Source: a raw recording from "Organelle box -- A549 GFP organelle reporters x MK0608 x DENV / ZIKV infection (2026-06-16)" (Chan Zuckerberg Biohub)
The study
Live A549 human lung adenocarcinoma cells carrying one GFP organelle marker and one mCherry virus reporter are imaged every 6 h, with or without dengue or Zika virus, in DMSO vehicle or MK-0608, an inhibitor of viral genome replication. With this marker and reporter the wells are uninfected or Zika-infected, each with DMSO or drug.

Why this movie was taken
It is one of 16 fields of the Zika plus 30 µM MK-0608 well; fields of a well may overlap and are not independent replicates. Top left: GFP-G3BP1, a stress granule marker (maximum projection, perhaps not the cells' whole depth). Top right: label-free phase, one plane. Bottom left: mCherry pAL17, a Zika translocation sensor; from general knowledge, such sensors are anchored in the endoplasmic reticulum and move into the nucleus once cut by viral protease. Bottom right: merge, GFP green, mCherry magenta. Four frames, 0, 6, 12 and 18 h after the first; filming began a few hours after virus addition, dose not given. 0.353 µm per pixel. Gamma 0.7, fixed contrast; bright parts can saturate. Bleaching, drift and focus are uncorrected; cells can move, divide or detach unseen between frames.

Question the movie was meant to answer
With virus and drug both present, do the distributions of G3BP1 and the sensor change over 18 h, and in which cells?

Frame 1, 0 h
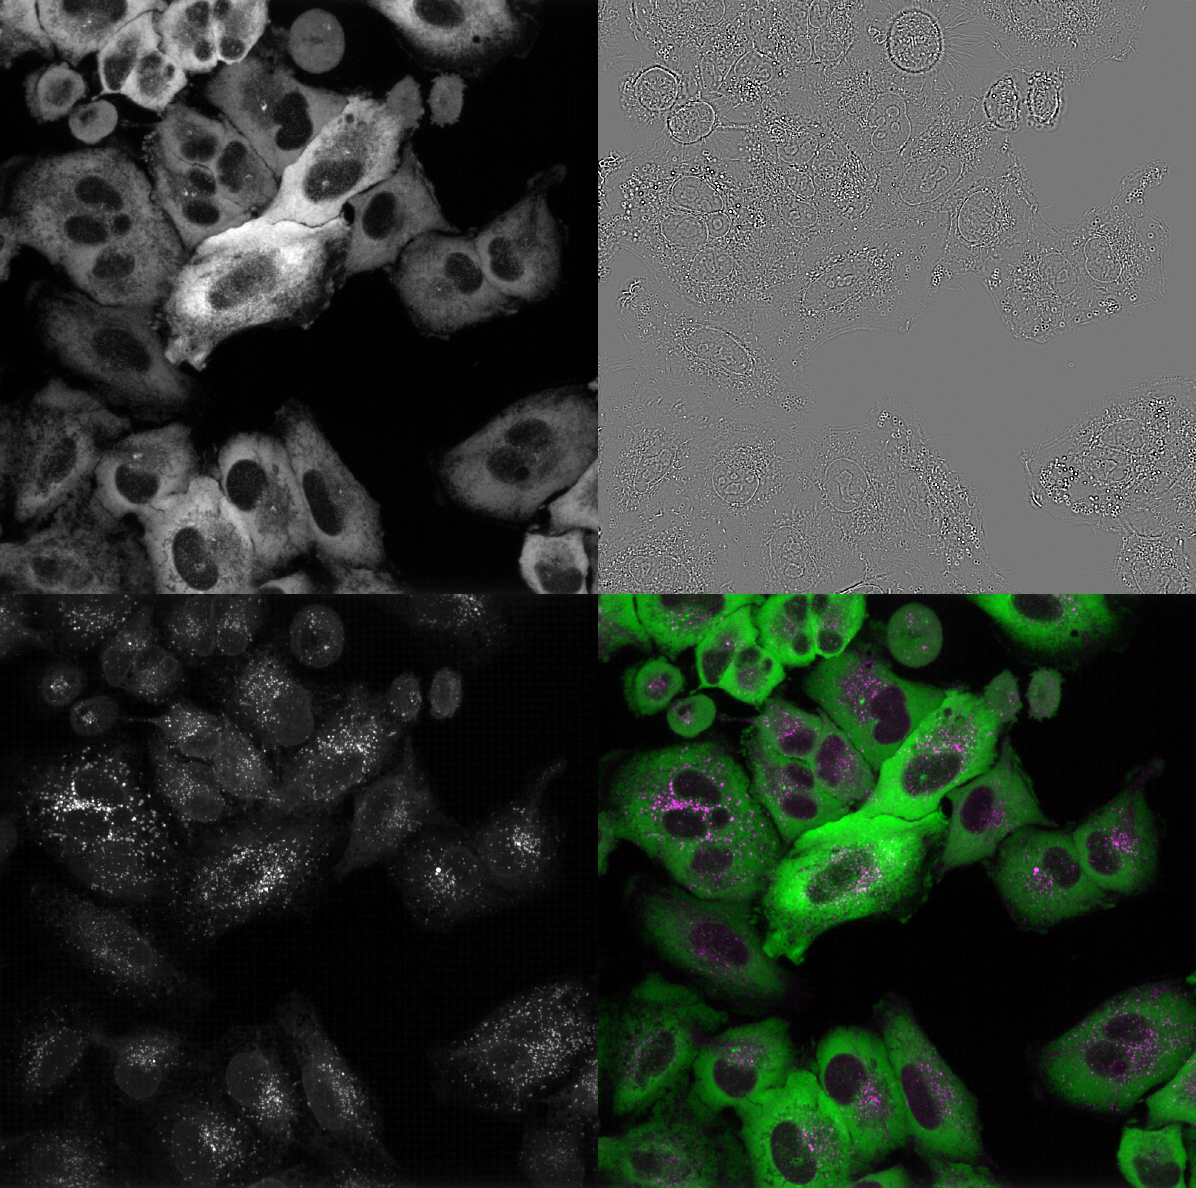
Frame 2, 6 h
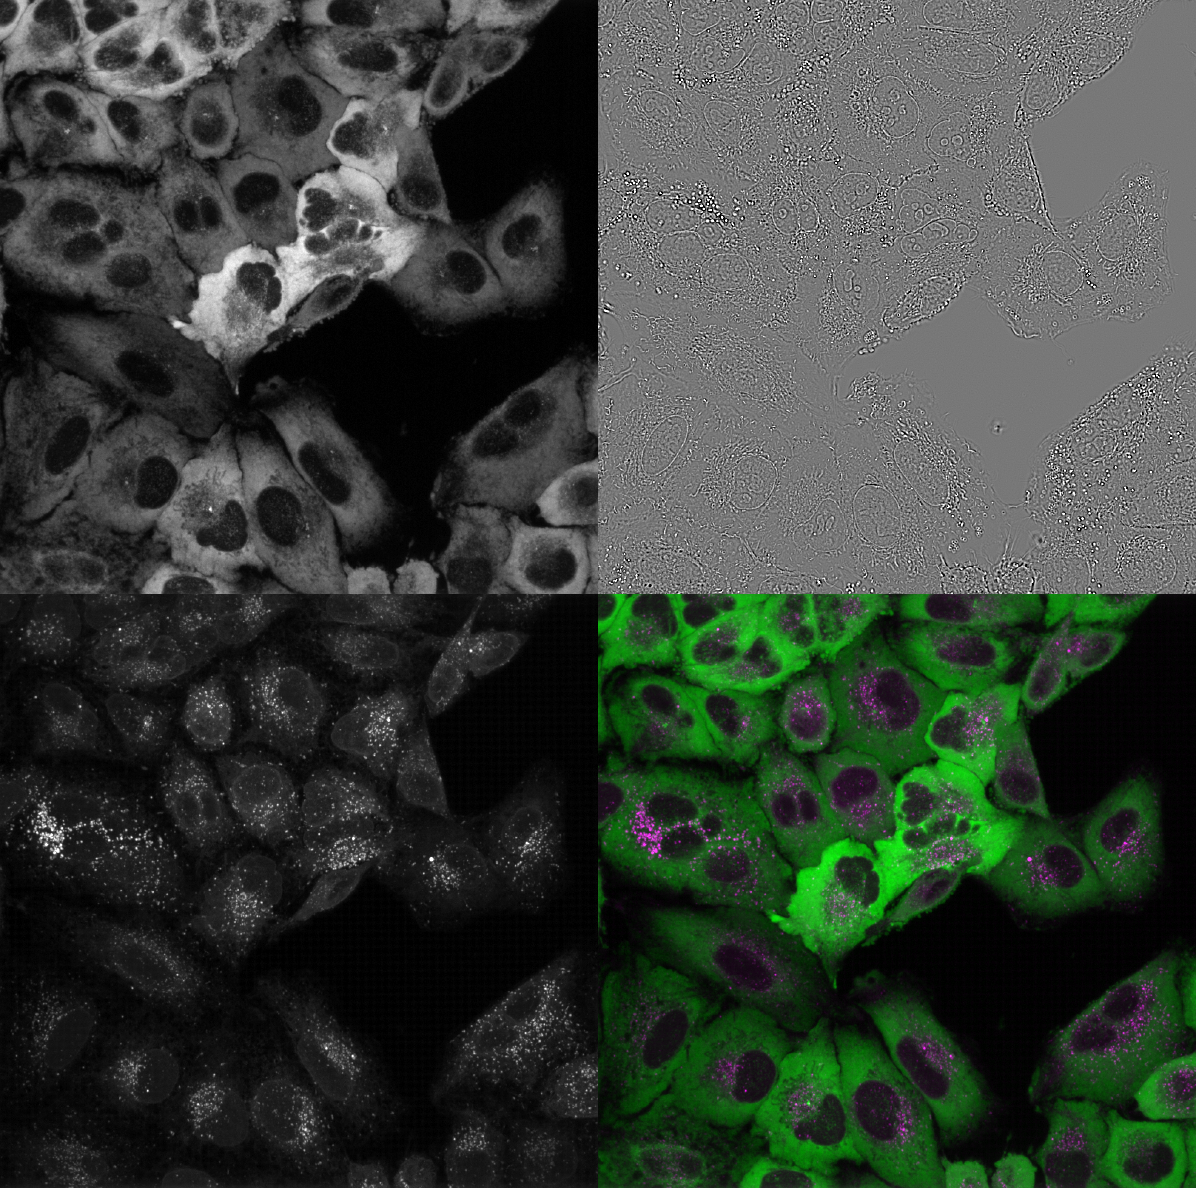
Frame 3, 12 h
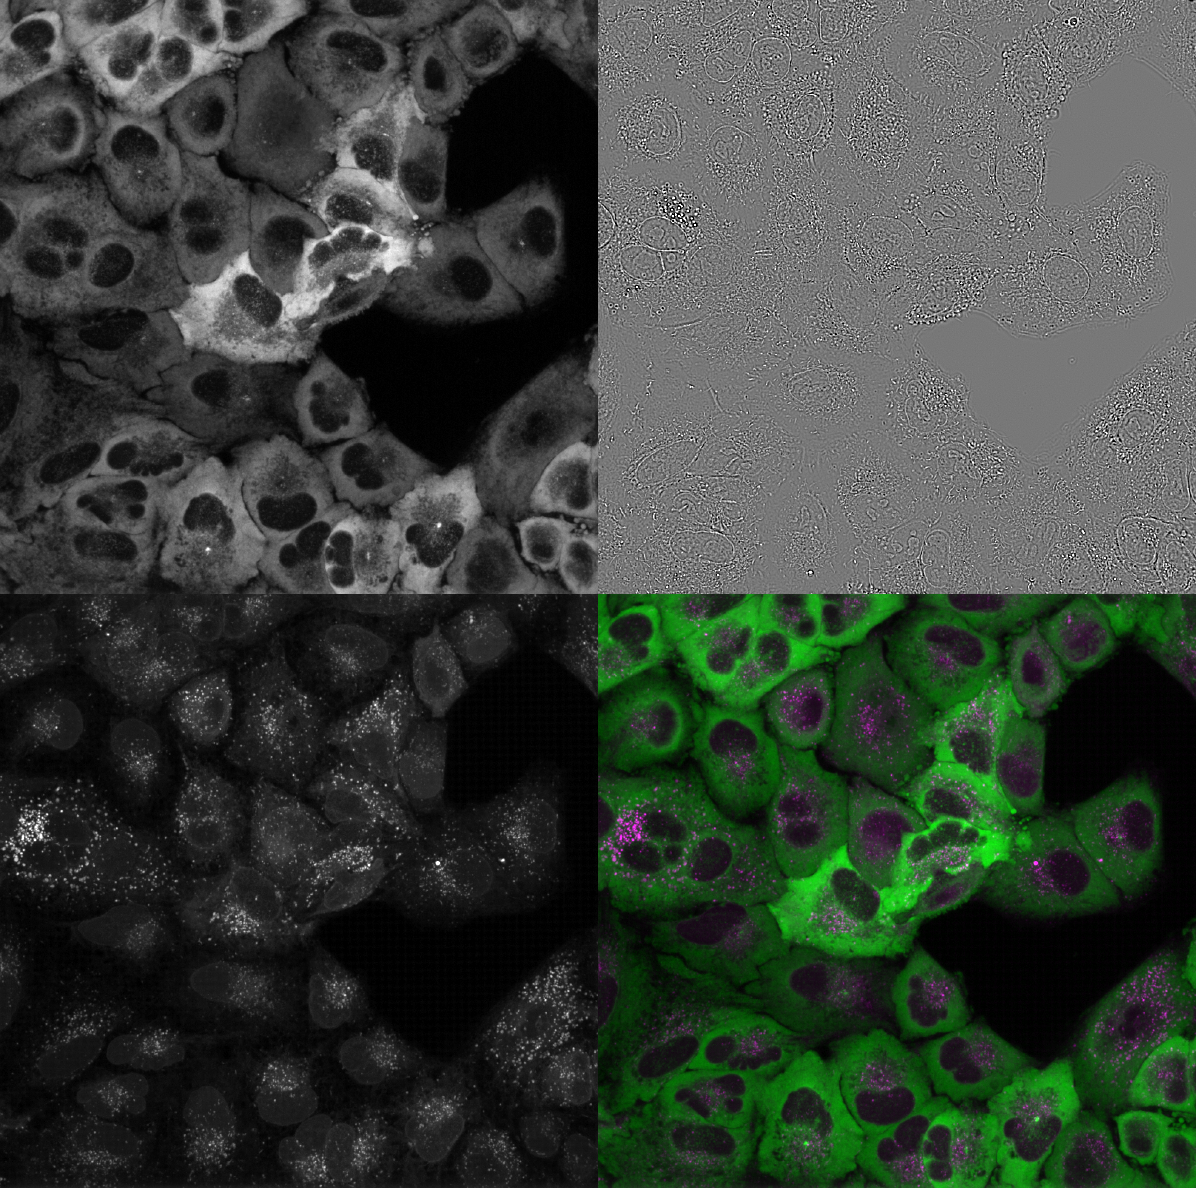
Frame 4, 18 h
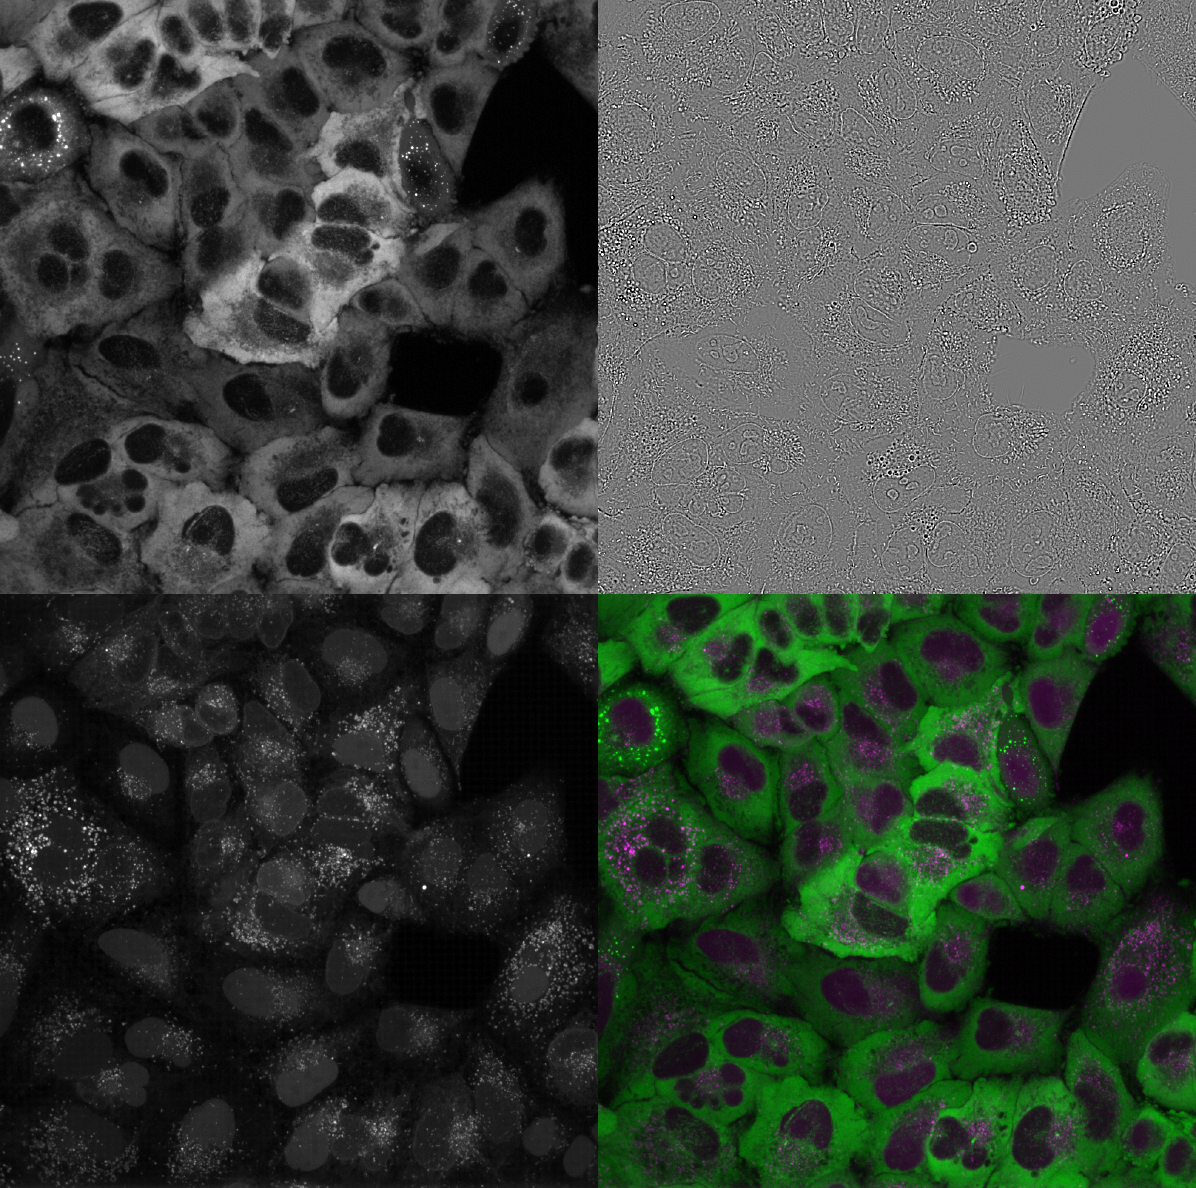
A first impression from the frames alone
Sensor enters about a third of nuclei within one 6 h interval, despite the drug. Clearly sensor-filled nuclei rise from almost none at 12 h to about a third of measured nuclei at 18 h, in cells that are not all neighbours. A scattered, near-synchronous onset looks more like one delayed round of infection crossing a protease threshold than like spread outward from one infected cell. Inference: the drug may slow genome copying in every infected cell, or it may lose potency late so that all infected cells resume together. These two explanations predict different onset distributions. Virus was not measured, and this is one well.

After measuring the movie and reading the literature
Zika sensor activates late despite the antiviral drug
In one well of Zika-exposed lung cells given a drug meant to block viral copying, a sensor of viral protease still moved into 24 of 42 scored nuclei in this field by 18 h (3 of 102 in uninfected wells), later and less fully than in the one undrugged infected field examined.

The sensor should sit in the endoplasmic reticulum until viral protease frees it to enter the nucleus (general knowledge; same design published). In uninfected cells it draws a bright rim around a dim nucleus. In this Zika plus MK-0608 field the rim fades and many nuclei fill evenly by 18 h.

Filling is real: 24/42 scored nuclei at 18 h here, 88/138 over three fields of the well, and 3/102 in two uninfected wells. A brightness rule gives 10/33, the first reader's third, but with more false positives. The GFP is a maximum projection and the red projection is not stated, so overlying reticulum could add nuclear signal; 8-bit gamma display can also saturate. Uninfected movies processed identically do not fill, and perinuclear signal falls as nuclei brighten, so neither projection, display nor my percentile averaging explains it.

The claimed suddenness is only partly right. By 12 h, 10/43 nuclei here already pass the rule against 2/90 uninfected. Earlier and later states correlate in two fields but not significantly in the main one, and one field was offset from uninfected wells from the start. Six-hour frames cannot show synchrony. Filled nuclei show no excess pairing; simulation says a single clean focus would have been found in two fields, but many small foci are untested, and Moran's I was weakly positive here.

The first reading lacked the undrugged comparison. Zika without drug reaches 34/55 at 12 h and 36/44 at 18 h; pooled drug fields reach 35/134 and 88/138. My stricter segmentation, which drops lobed nuclei, gave no significant 12 h difference in count (7/16 against 17/81, p=0.065), so the lag at 12 h depends on counting lobed nuclei.

The favoured explanation is an incomplete block: the drug slows protease build-up. This is inference. Viral RNA, protein, dose and replicate wells, all needed, are absent; one well each cannot separate a drug effect from different virus input. Late drug loss and protease from incoming genomes remain possible.

The record reports no result. The nearest opened paper shows this compound inhibiting Zika in Vero cells, with near-complete antigen block at 11 µM, which makes escape at 30 µM in A549 somewhat unexpected, though cell type and timing may explain it. What remains new is per-nucleus sensor counts under the drug, found nowhere in a limited search. Partial escape from a nucleoside inhibitor is ordinary. The practical message: this well should not be treated as free of viral protein production at 18 h.

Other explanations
1. Well-to-well difference in virus input or cell state, with little drug effect: about 20%. One well per condition cannot exclude it.
2. Late loss of drug so that all cells resume together: about 8%. Against: 35/134 nuclei filled by 12 h against 2/90 uninfected, graded onset. No re-dosing test.
3. Protease from incoming genomes with copying fully blocked: about 8%. For: the sensor reads protease, not RNA. Against: little at 0 and 6 h, then a steep rise.
4. Mainly cell-to-cell spread: about 3%. Against: no pair excess in 3 of 3 fields, with good power for a single clean focus in two. For: weak Moran's I in D6_2.
5. Artefact (focus, bleaching, GFP leakage, division, drug fluorescence, projection): about 1%. Uninfected wells with and without drug, handled alike, do not fill.

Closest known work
Nearest: PMC4862633 (opened), 7DMA (same compound as MK-0608, general knowledge) on Zika in Vero cells. Same: dose-dependent inhibition; potency kept when added up to ~10 h, with RNA rising at 10-12 h. Differs: bulk RNA and fixed antigen, Vero, near-complete antigen block at 11 µM.
PMC9640912 (opened): FlavER, an ER-anchored sensor cut by flavivirus protease, entering the nucleus from ~8 h after dengue infection and increasing. Same: sensor principle and gradual filling. Differs: dengue, U2OS/Huh7, no polymerase inhibitor in the passages read.
PMC6630443 (not opened, abstract seen): Usutu virus persisting in Vero and resisting extinction by antiviral nucleosides.
Left as new: only live per-nucleus protease-sensor counts for Zika under this drug in A549. Pahmeier 2021 and McFadden 2018, cited in PMC9640912, were not read.

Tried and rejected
First nucleus/ring ratio without cleaning: included gaps between cells and gave high ratios in uninfected wells. Brightness rule: up to 14% false positives. Strict segmentation undercounted lobed nuclei (C6_9 18 scored at 18 h against 44 when relaxed), so the relaxed version was added; both are reported. C6_9 clustering at 18 h (p=0.013) rests on three unfilled nuclei and was not used. Rim ratio at 18 h rises with ring brightness in D6_2 and D6_13 (rho 0.45, 0.47): expected if filled cells have emptied their cytoplasm, but an expression effect is not excluded. One cell in D6_2 has bright G3BP1 granules at 18 h and a filled nucleus: a single case, not pursued.

